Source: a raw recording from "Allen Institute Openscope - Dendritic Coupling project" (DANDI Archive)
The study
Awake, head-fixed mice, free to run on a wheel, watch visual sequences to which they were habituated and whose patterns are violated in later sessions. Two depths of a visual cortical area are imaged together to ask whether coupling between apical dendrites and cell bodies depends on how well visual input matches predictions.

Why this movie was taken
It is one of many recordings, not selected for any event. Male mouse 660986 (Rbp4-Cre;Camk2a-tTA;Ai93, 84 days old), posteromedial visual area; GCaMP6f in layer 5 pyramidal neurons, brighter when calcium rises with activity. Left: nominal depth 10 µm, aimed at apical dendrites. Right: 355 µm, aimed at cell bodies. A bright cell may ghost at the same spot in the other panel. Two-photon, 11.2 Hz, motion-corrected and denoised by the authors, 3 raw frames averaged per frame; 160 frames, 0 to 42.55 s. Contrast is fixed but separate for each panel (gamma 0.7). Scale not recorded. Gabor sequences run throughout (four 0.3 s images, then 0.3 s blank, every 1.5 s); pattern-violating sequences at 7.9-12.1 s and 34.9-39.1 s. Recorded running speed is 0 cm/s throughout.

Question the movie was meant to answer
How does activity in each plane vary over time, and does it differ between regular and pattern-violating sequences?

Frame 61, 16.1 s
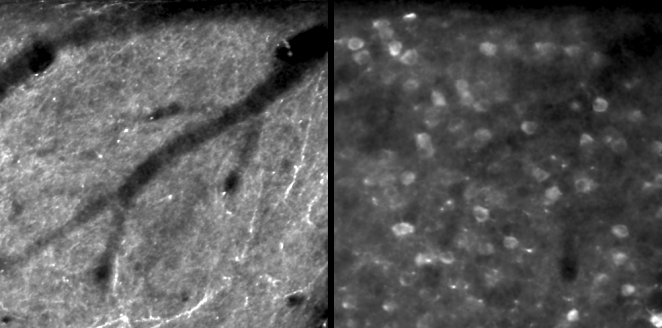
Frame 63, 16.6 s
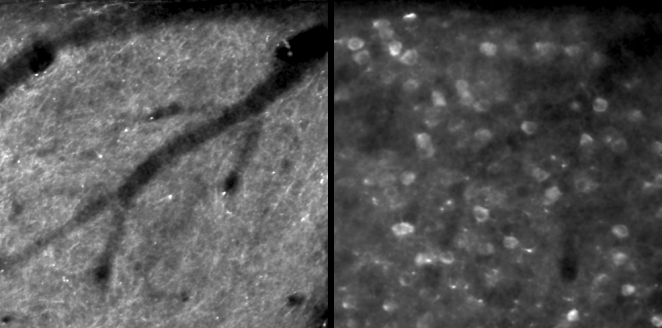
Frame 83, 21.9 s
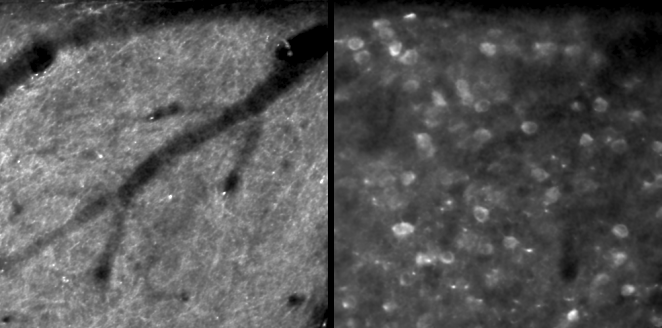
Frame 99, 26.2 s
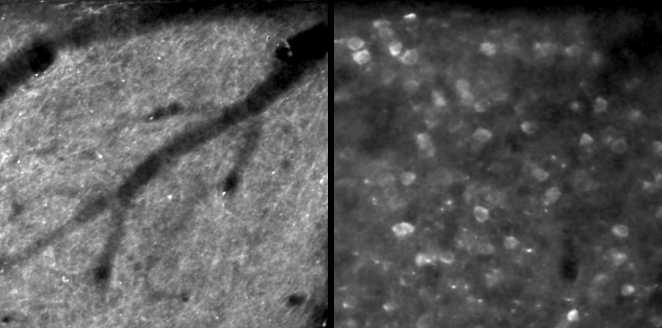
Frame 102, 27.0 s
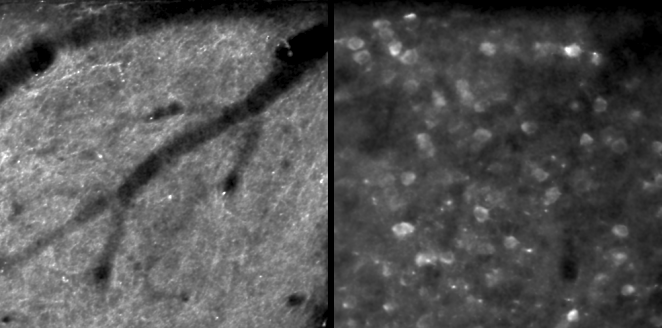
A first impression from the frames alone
One normally faint ring-shaped soma switches on around three separate tuft events. This ring-shaped cell is almost invisible in most sampled frames. It becomes a clear ring at 15.8-16.1 s, 30.8 s and 33.7-34.0 s, each at or within about one step of a large tuft event (16.1, 31.0 and 33.7 s). Branches toward the same side of layer 1 light up in all three. The notes mention the ring each time but do not link the occasions. It is visible at 15.8 and 30.8 s, before the tuft peaks at 16.1 and 31.0 s. If real, that order would fit somatic spikes preceding tuft calcium, though indicator kinetics and the slow frame rate prevent a firm order. Repeated coincidence makes it a better parent candidate than the corner soma, which was silent at 28.1 s, but shared input to several cells would look the same.

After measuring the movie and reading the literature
Faint ring cell follows the visual stimulus clock
A dim layer 5 cell does brighten around three large dendrite flashes, but those flashes light mostly different branches, and the cell fires three more times with no large flash; all six of its events fall at the same point of the 1.5 s picture cycle, so it is better explained as responding to the pictures than as owning those dendrites.

A faint ring-shaped layer 5 soma does switch on around three large layer 1 events (3 of 3). It leaves baseline at frames 60, 116 and 127, within one frame of tuft peaks at 61, 117-118 and 128. The ring shape is plain and its surroundings keep still, so motion, focus and crosstalk are poor explanations.

What the claim needs, and lacks, is a traced trunk and faster frames. Neither is available, so parenthood and order of soma and tuft are untested.

What can be measured goes against one common parent. Branch overlap between events is 10%, 2% and 5%, against 89% within an event and 66% when a tuft truly repeats at frame 106. Two of the three pairs overlap at chance; 117 and 127 share slightly more than chance, so a small common branch set is not excluded. Each event also has a different, much brighter soma, though those pairings are coincidences too. The ring has three more events, at 3.75, 6.69 and 11.24 s, with no response from any tuft mask: 3 of 6 ring events are tuft-silent. This alone would not refute parenthood, since somatic events often fade before the tuft (PMC6974354).

What the six events share is timing. They fall at 0.69-0.79 s of the 1.5 s Gabor cycle (R=0.99), for 90 of 90 choices of ROI and threshold. The test was chosen after seeing the times, so it was repeated. In the same mouse eight days later, eight rises were again locked (R=0.97, best period again 1.50 s; 83 of 89 settings p<0.01). Under natural movies, 0 of 159 settings reached p<0.01, though the cell's identity there is less sure. The lag differs by about 0.2 s between sessions, unexplained but within about a frame.

The three largest tuft events all fall in ring cycles (p=0.006, post hoc); for all six tuft events it is 3 of 6 (p=0.09). In the repeat session there was no excess (p=0.44 for large events, 0.21 including small ones).

The movie holds denoised frames averaged in threes. That can blur onsets by a frame, but cannot create a ring or a 1.5 s phase; the random draws used the same frame grid. The excerpt is short, so response rates are rough.

The best reading, an inference, is an unreliable stimulus-locked cell (6 of about 28 cycles), active in the same part of the cycle as several neurons with tufts in view. The claim covers one cell in two Gabor sessions of one mouse. Sequence-responsive layer 5 cells are already described in PMC10192216; only this example is new.

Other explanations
1. Common parent of all three tufts (first reader's idea): at most 3%. 3 of 6 soma events tuft-silent; 2 of 3 branch pairs overlap at chance and the third only slightly above.
2. Parent of one tuft, or of a small branch set shared by 117 and 127: about 10%. Not excluded; 127-130 mixes several cells (11 ROIs start at 127), and 117/127 overlap is slightly above chance.
3. Its tuft lies out of view, or its events fade before layer 1: plausible, compatible with the best explanation, untested here.
4. Shared population or arousal fluctuation: may contribute (panel means rise at 6 of 6 ring onsets, 77-97th percentile left and 63-99th right); alone about 8%, because it does not predict 1.5 s phase precision in two sessions.
5. Crosstalk from layer 1: under 3%. The same spot in layer 1 stays flat at 15, 26 and 43, though it does rise at 61, 116-118 and 127-130, when branches pass there; at 127 the deep signal peaks one frame earlier and is ring-shaped.
6. Motion or focus: under 3%; nearby puncta and cells keep position.
7. Denoising or averaging: cannot create the ring or a 1.5 s phase, but can smear timing across frames.

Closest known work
Nearest: PMC10192216 (opened in part). Same: Rbp4-Cre;Ai93 layer 5 cells, 1.5 s A-B-C-D-gray sequence, example ROIs responding consistently to it. Differs: a different mouse cohort and primary visual cortex. It says Gabor positions were resampled each day; whether that applies to this 'fixed' block is unknown.
PMC6974354 (opened in part). Same: almost all tuft events appear in the soma, about 40% of somatic events do not reach the tuft, which would allow the ring's tuft-silent events. Differs: sparse labelling and reconstruction, so pairing is proven there; it warns that dense labelling contaminates dendritic signals.
PMC10860604 (opened in part). Same stimulus family; states that soma and dendrites were not recorded in the same neurons.
PMC7132908 (abstract only): sparse, unreliable evoked responses in mouse visual cortex, different stimulus.
Left as new: only one locked, unreliable cell in posteromedial cortex in two sessions; no new kind of result.

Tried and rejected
Common parent by branch overlap (2-10% against 89% and 66% controls; shift nulls). Layer 1 pixels lit at every ring event (none in all six; none in more than 3 of 8 in the repeat). Tuft response at tuft-silent ring events (none). A circular-shift test gave three hits in only 0.6% of shifts, but ignores that both series follow the stimulus; replaced by counts per cycle. Somatic-before-tuft order: not resolvable at 0.27 s per frame. Ring activity against violations: 1 of 6 events (11.24 s) lies in a violating block, none in the second block; too few to test.

